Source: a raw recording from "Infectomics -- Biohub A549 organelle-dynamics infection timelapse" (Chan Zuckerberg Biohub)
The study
The archive films live A549 human lung adenocarcinoma cells carrying fluorescent reporters, by light-sheet fluorescence and label-free microscopy, with or without virus. With this marker there are 45 dengue fields (five wells) and 9 uninfected control fields (one well). Fields of one well can overlap, so they are not independent replicates.

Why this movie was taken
It is one field of this systematic collection, not chosen for what it shows, and may be uneventful. Cells received dengue virus at MOI 5. Left panel: green is G3BP1, a cytosolic protein that gathers in stress granules; magenta is pAL40, a viral infection reporter. The record does not explain its design; from general knowledge, such flavivirus sensors are anchored in the endoplasmic reticulum and move into the nucleus once cut by the viral protease. Right panel: label-free phase of the same field, one plane. 67 frames, 30 min apart, from 5 h to 38 h after infection (taking the archive's 'hours post perturbation' as the first frame); 0.227 µm per pixel. Fluorescence is a projection that may not span the cells' whole depth, at fixed contrast with gamma 0.7; the brightest parts can saturate. Bleaching, drift and focus are uncorrected.

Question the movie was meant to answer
Do the distributions of the infection reporter and G3BP1, and the cells' appearance, change over this period, and if so when and in which cells?

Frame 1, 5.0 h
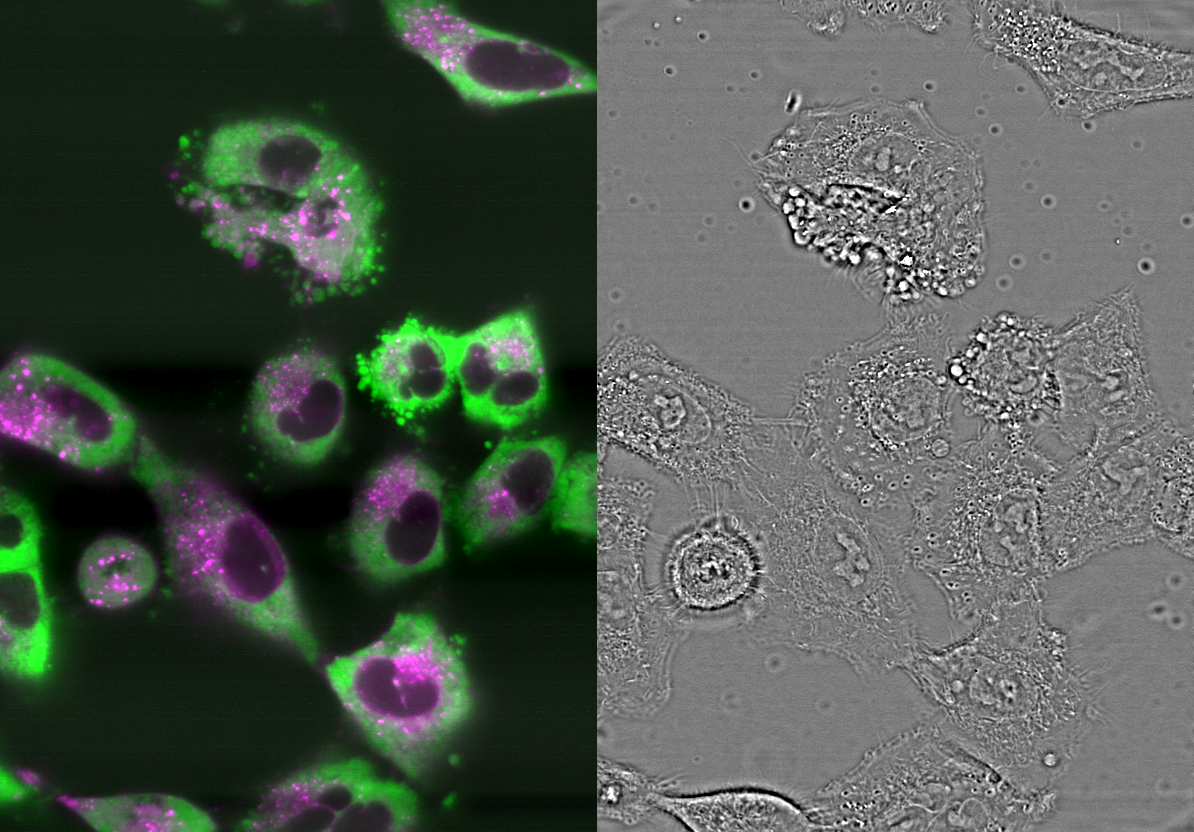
The A549 cells are an epithelial-like lung tumour line, here exposed to dengue virus for about 5 h. After entry by endocytosis, dengue's RNA genome is translated at the endoplasmic reticulum, where the NS2B-NS3 protease cuts the viral polyprotein and replication compartments later form. If pAL40 is a typical ER-anchored sensor, that protease should release it into the nucleus. G3BP1 probes a different response: when translation initiation stalls, it condenses with untranslated mRNA into stress granules, which flaviviruses are reported to suppress.

Most cells still look uncommitted to either outcome. G3BP1 is spread through the cytoplasm and excluded from nuclei, with no convincing stress granules. pAL40 sits mostly in puncta clustered beside the nucleus, probably in secretory or endolysosomal compartments, rather than as a plain ER network. Nuclei are largely dim, but the elongated central cell has a faint nuclear haze and rim, a baseline to watch rather than proof of cleavage.

The cells are already heterogeneous. Most are flat and spread; a rounded one with retraction fibres and no distinct nucleus is probably in mitosis. Two other groups are blebbing or vesiculated at their margins, and their G3BP1-bright beads lie in those surface protrusions, so they are not stress granules. Such blebbing can come from cortical contraction as new daughters respread as well as from injury, so it says nothing yet about dengue.

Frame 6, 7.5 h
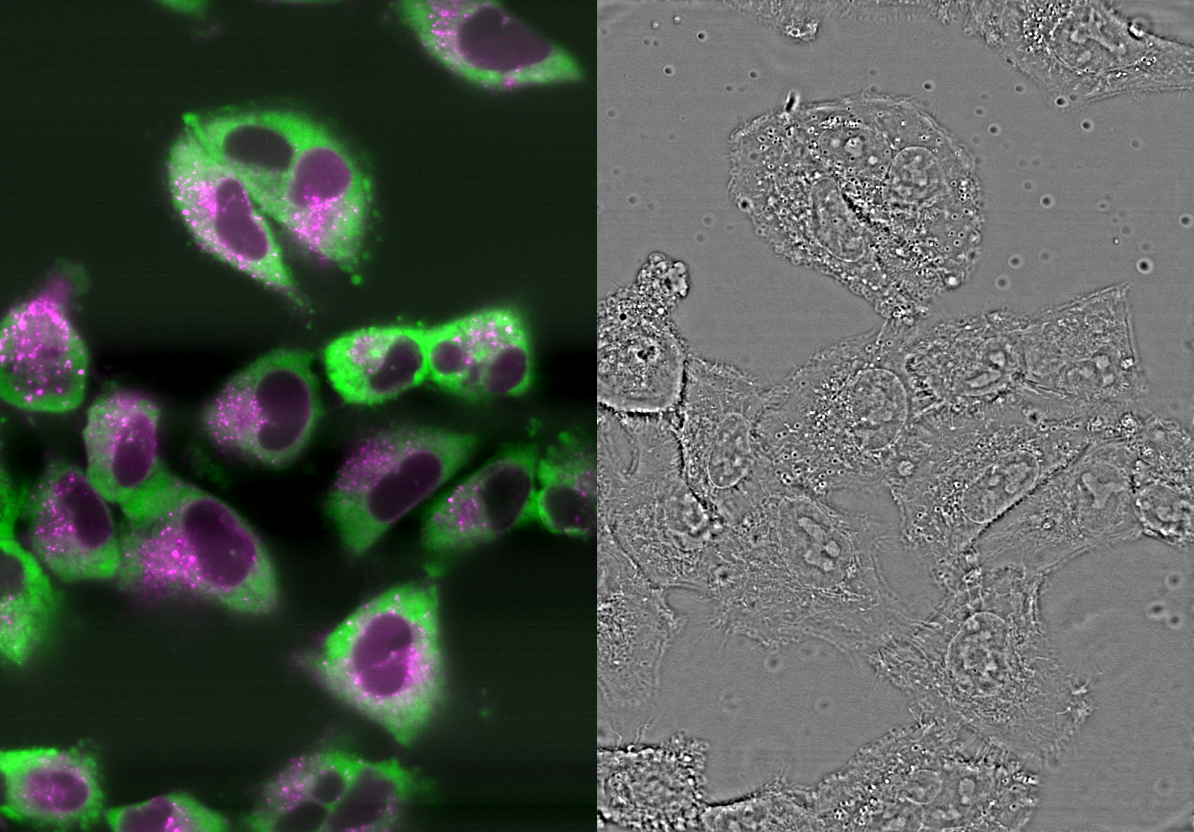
Cell division, not cell death, dominates this interval, so dengue exposure has not stopped the cycle in these cells. The rounded cell beside the elongated central cell was indeed mitotic: it had split into two daughters by 5.5 h, and both have since flattened and re-adhered. A second cell, near the lower edge, rounded at 5.5 h and apparently divided by 6.0 h.

Both sets of blebbing cells recovered within about an hour. The upper one resolved into two pAL40-rich cells with clear nuclei, so its blebbing was probably cortical contractility as new daughters respread.

Several recently divided cells carry pAL40 nuclear haze. Viral cleavage could cause this, but so could reporter mixing while the nuclear envelope was open; the central cell's haze shows no clear sustained rise. G3BP1 remains diffuse, without convincing stress granules. The left-edge cell has contracted and thickened, with a blebbed protrusion; its fate is still open.

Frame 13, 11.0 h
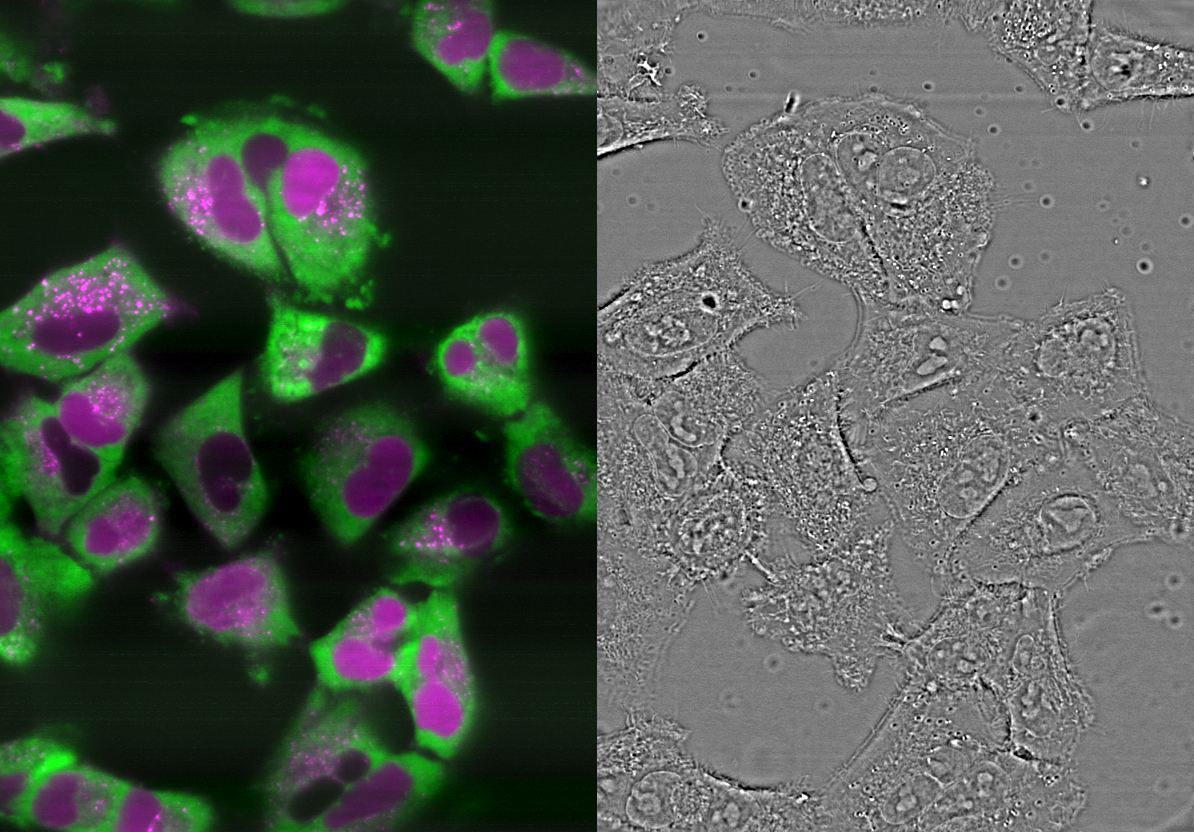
The first sustained shift of pAL40 into nuclei appears, and it fits dengue protease activity releasing the reporter from its membrane anchor. The strongest evidence comes from cells that never rounded up. In the flat cell beside the now spindle-shaped one, nuclear pAL40 climbs from about 9 h while its perinuclear puncta fade, and a nucleus in the upper cluster brightens similarly. Mixing at mitosis cannot explain these, so cleavage now looks more likely, although reporter expression or background drift remains possible. The spindle-shaped cell lost puncta yet kept a dark nucleus, so fading puncta alone are not a sign of cleavage.

Cells still divide: a lower cell rounded at 9 h, its left neighbour by 10 h, and an upper one was splitting at 10 h. Nuclear pAL40 in these daughters is harder to interpret, because envelope breakdown could admit reporter.

G3BP1 stays diffuse; its bright beads are blebs on respreading daughters. The left-edge cell reflattened with a dark nucleus, so its contraction was reversible.

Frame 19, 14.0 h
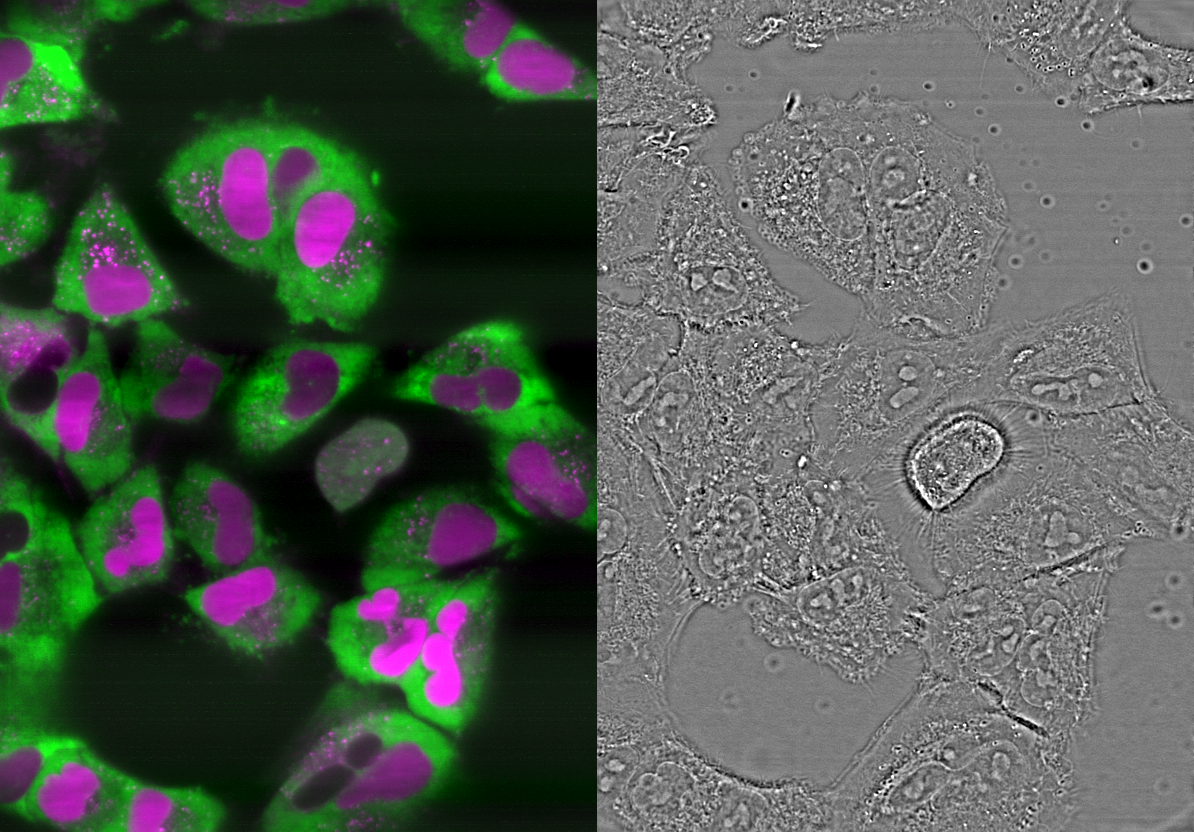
Nuclear pAL40 now rises both in cells that do not divide and in cells that have just divided. The spindle-shaped cell and the left-edge cell both had dark nuclei at 11 h. They rounded at 11.5 and 12 h, and each had split in two within half an hour, with pAL40 already in the daughters' nuclei. Division alone is a poor explanation: uninfected cells filmed the same way divide and leave daughters whose nuclei stay darker than the reporter beside them. More likely some pAL40 had already been cut free, and this soluble pool was collected by the nuclei as they reformed. In the left-edge daughters nuclear reporter roughly doubles across division and keeps climbing to about three times its 11 h level by 14 h, as continuing cleavage would predict; the spindle cell's daughters stay modest, though now above their cytoplasm.

In non-dividing cells of the upper cluster, nuclear pAL40 keeps climbing, as expected if viral protease continues to release it. The lobed nuclei of the lower cluster become the brightest. Dark nuclei persist in the bottom and left clusters, arguing against uniform background drift.

The flat, pAL40-positive cell rounded from 13.5 h and its nuclear signal dispersed, probably through envelope breakdown at mitotic entry. If it is infected, infection has not blocked that entry. G3BP1 still forms no convincing stress granules.

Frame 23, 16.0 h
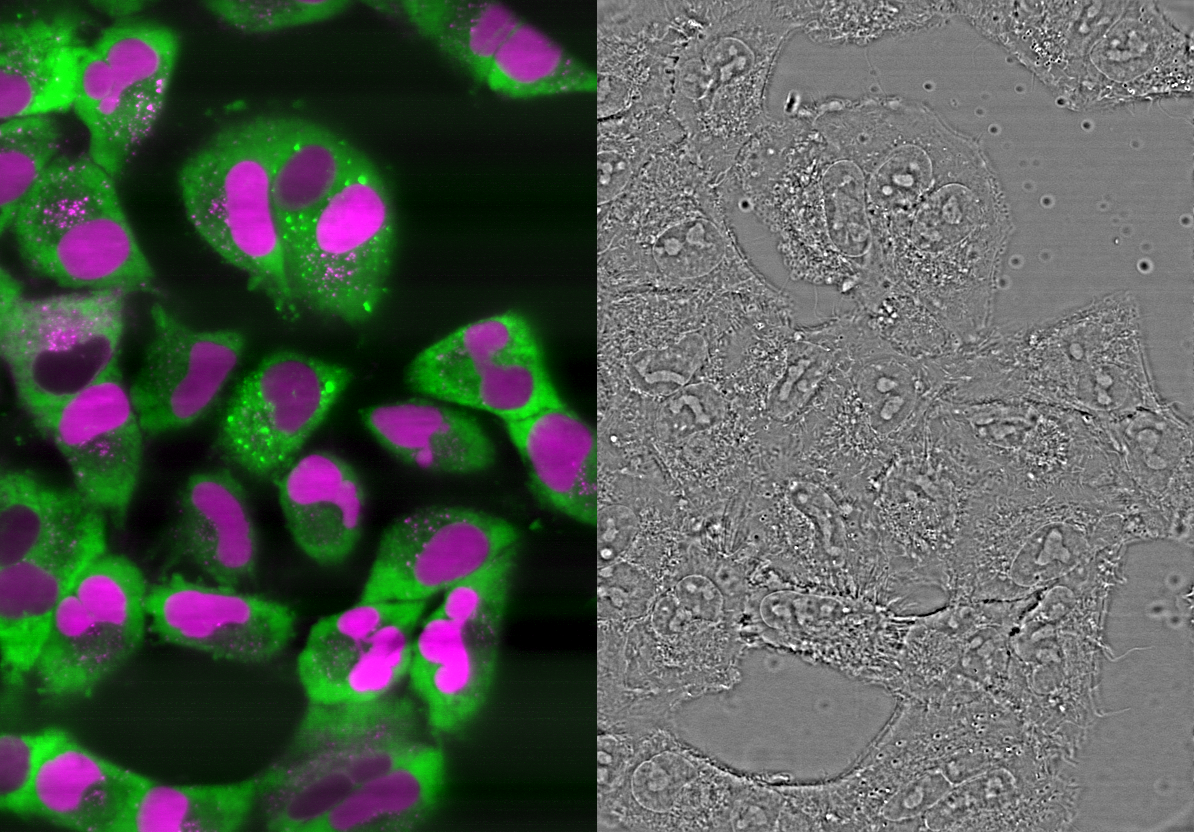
The first convincing stress-granule-like G3BP1 condensates form, in the non-dividing cell beside the mitotic one. Its cytoplasm is only slightly uneven at 14.0 h. By 14.5 h it holds puncta and a larger body next to the nucleus; by 15.5 h puncta fill the cytoplasm, and they persist at 16.0 h. The cell stays flat, so these are not blebs. In the upper cluster, puncta follow from about 15.5 h, mainly around the right-hand nucleus, though some at the margin could be protrusions.

Stalled translation, perhaps through PKR sensing viral double-stranded RNA, is a plausible trigger, but nothing here tests it. The first responder has only moderate nuclear pAL40, while the lower cluster's brightest nuclei sit in cells with diffuse G3BP1. Granules therefore do not simply track the reporter; viral suppression might contribute.

The rounded pAL40-positive cell divided by 14.5 h, and both daughters regained bright nuclei, probably by reimport. The bottom cluster's dark nuclei are now filling modestly; one at the left remains dark.

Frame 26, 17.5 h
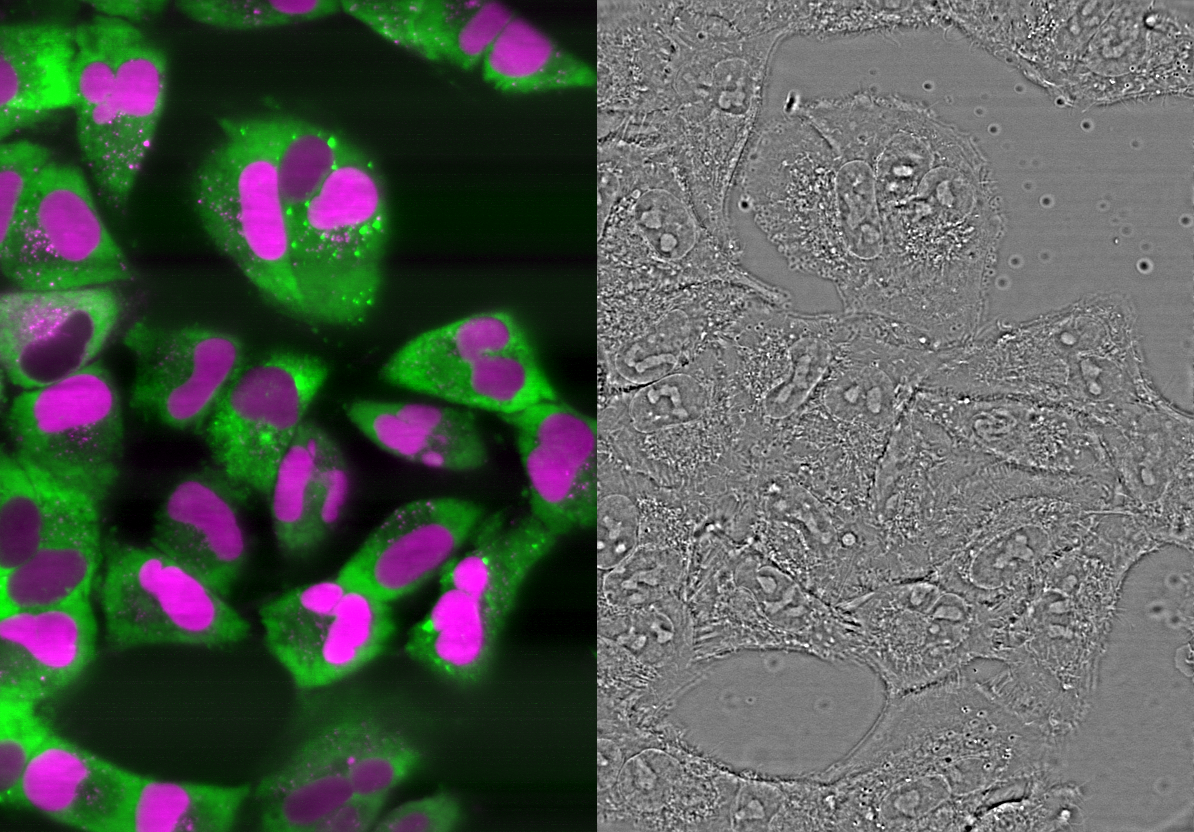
Stress granules are proving reversible in one cell while persisting in its neighbours. In the first responder, the many discrete G3BP1 puncta of 16.0 h thin out by 16.5 h. By 17.5 h its cytoplasm is mostly finely uneven, with a few bodies left near the nucleus, so G3BP1 has largely returned to the cytosol. Translation may have restarted there, or viral products may be dispersing the granules; oscillating stress granules are known from other RNA virus infections, so a second wave is worth watching for. Its nuclear pAL40 changes little meanwhile.

In the upper cluster, condensates remain around the right-hand and upper nuclei, fewer but larger, consistent with fusion. At 17.5 h bright G3BP1 bodies also appear beside a very pAL40-rich nucleus in the lower cluster's right-hand cell. That would weaken my contrast between bright reporter and diffuse G3BP1, but this cell has narrowed, so folded or thickened cytoplasm could contribute.

The left-hand dark nucleus still excludes pAL40, implying little or no cleavage there.

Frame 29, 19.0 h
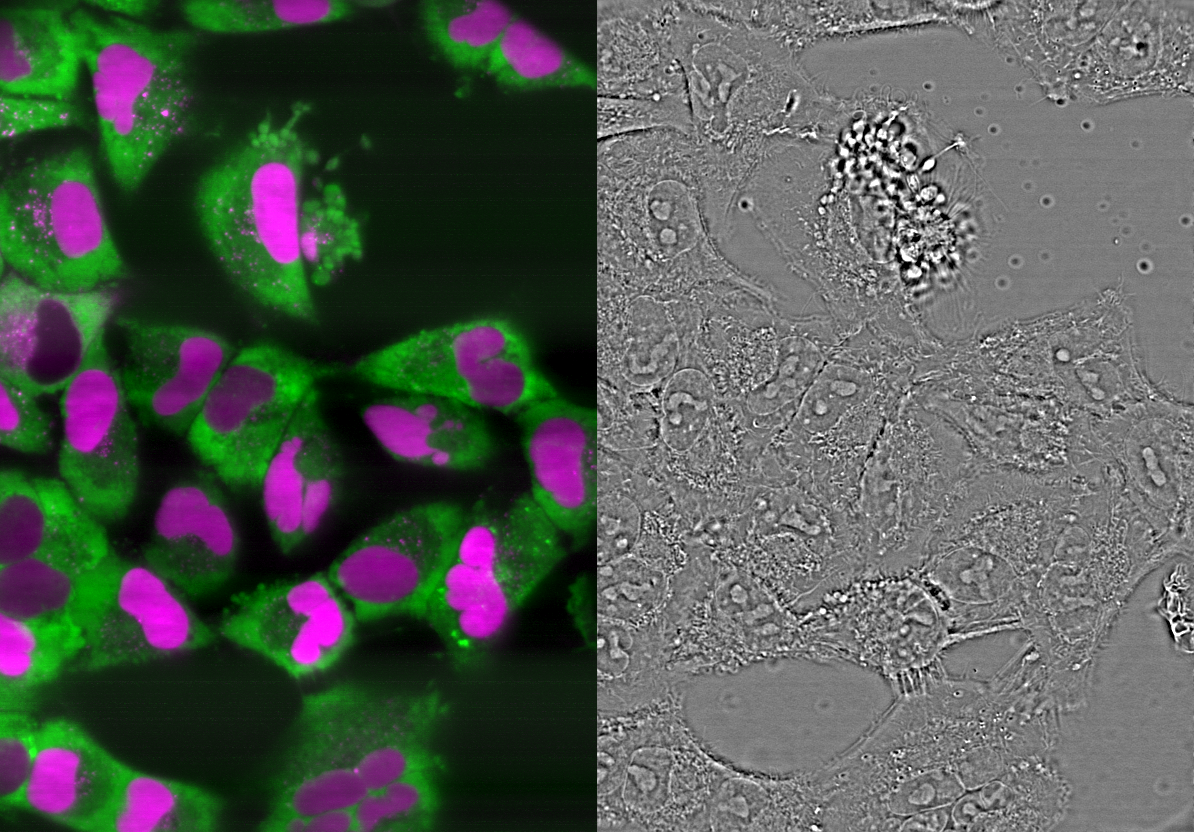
Cell death now appears in the upper cluster, one cell after another. By 18.0 h the cell with the dimmer, upper nucleus has collapsed into a dense, blebbed mass with a rounded pAL40-positive body. Its right-hand neighbour stays spread at 18.5 h, then shrivels into beaded fragments by 19.0 h, leaving only a small pAL40 remnant. Neither showed the smooth mitotic rounding that preceded earlier, reversible blebbing, and the loss of intact nuclei suggests an apoptosis-like death, though recovery has not been formally excluded.

Both cells lay where G3BP1 condensates had persisted, so unresolved stress may have preceded death. Yet the surviving left-hand cell has an equally bright nucleus and diffuse G3BP1: nuclear pAL40 alone does not predict collapse.

The first responder's G3BP1 has become almost smooth, with no second wave so far, and bodies in the lower cluster's right-hand cell have dwindled. That cluster's left-hand cell is now contracting and blebbing on retraction fibres; its fate is open.

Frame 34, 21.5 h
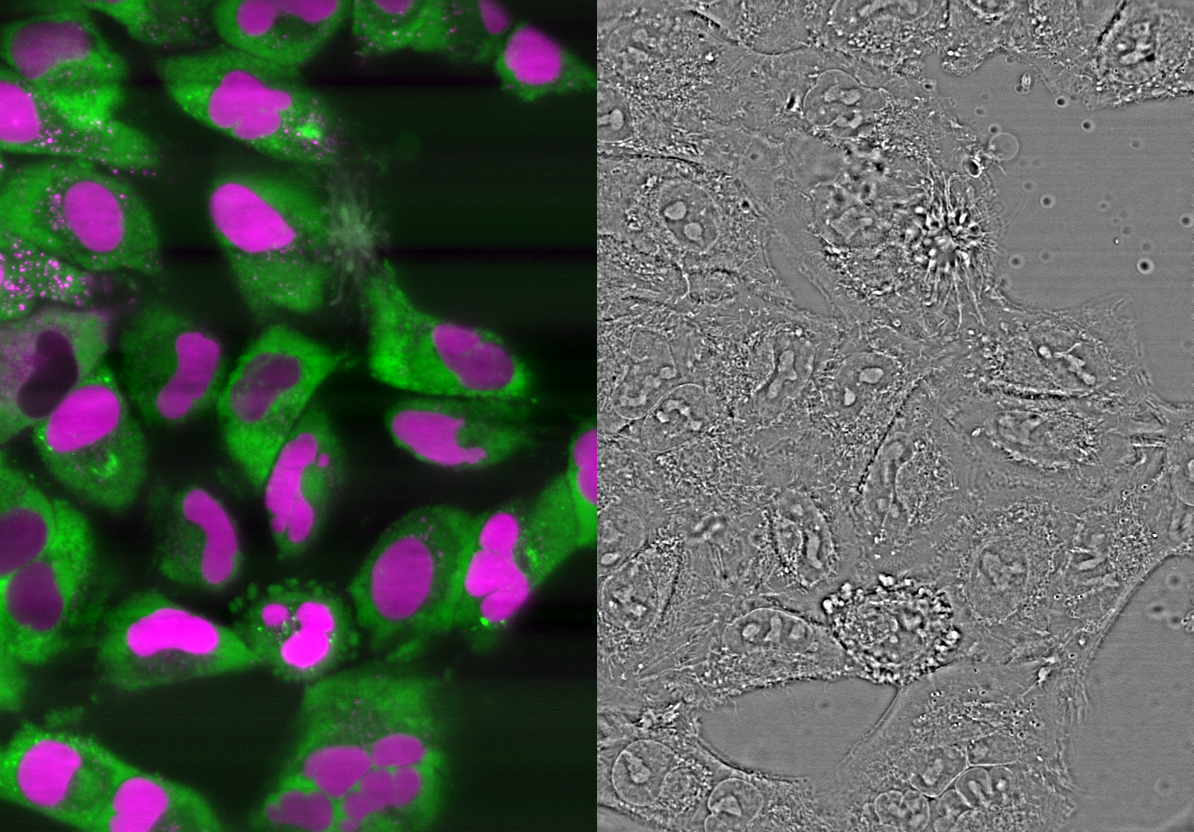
The two collapsed cells in the upper cluster are now clearly dead, and recovery can be excluded. One breaks into pale, swollen blebs that disperse by about 20 h. The other forms a beaded ball at 19.5 h, then loses nearly all its G3BP1 and is a faint, spiky remnant by 21.0 h; cytosol probably leaked out as its membrane failed, as in secondary necrosis. Their bright-nucleus neighbour stays spread and merely turns its nucleus.

The lower cluster's contracted cell has blebbed for over two hours, outlasting the earlier reversible episodes, and its lobed nucleus has separated into rounder pAL40-positive bodies. Apoptosis is likely but not complete.

The first responder, smooth at 19.0 and 19.5 h, now has its second wave: G3BP1 puncta return at 20.0 h, thin out by 20.5 h and are nearly gone by 21.0 h, while the cell stays spread. This wave is smaller and shorter than the one at 14.5-16.0 h. Repeated condensation in one cell fits translational arrest that is switched on and off, rather than a single irreversible block. Elsewhere condensation remains unsynchronized: the cell below the dark nucleus acquires puncta at 21.0 h. The dark nucleus still excludes pAL40.

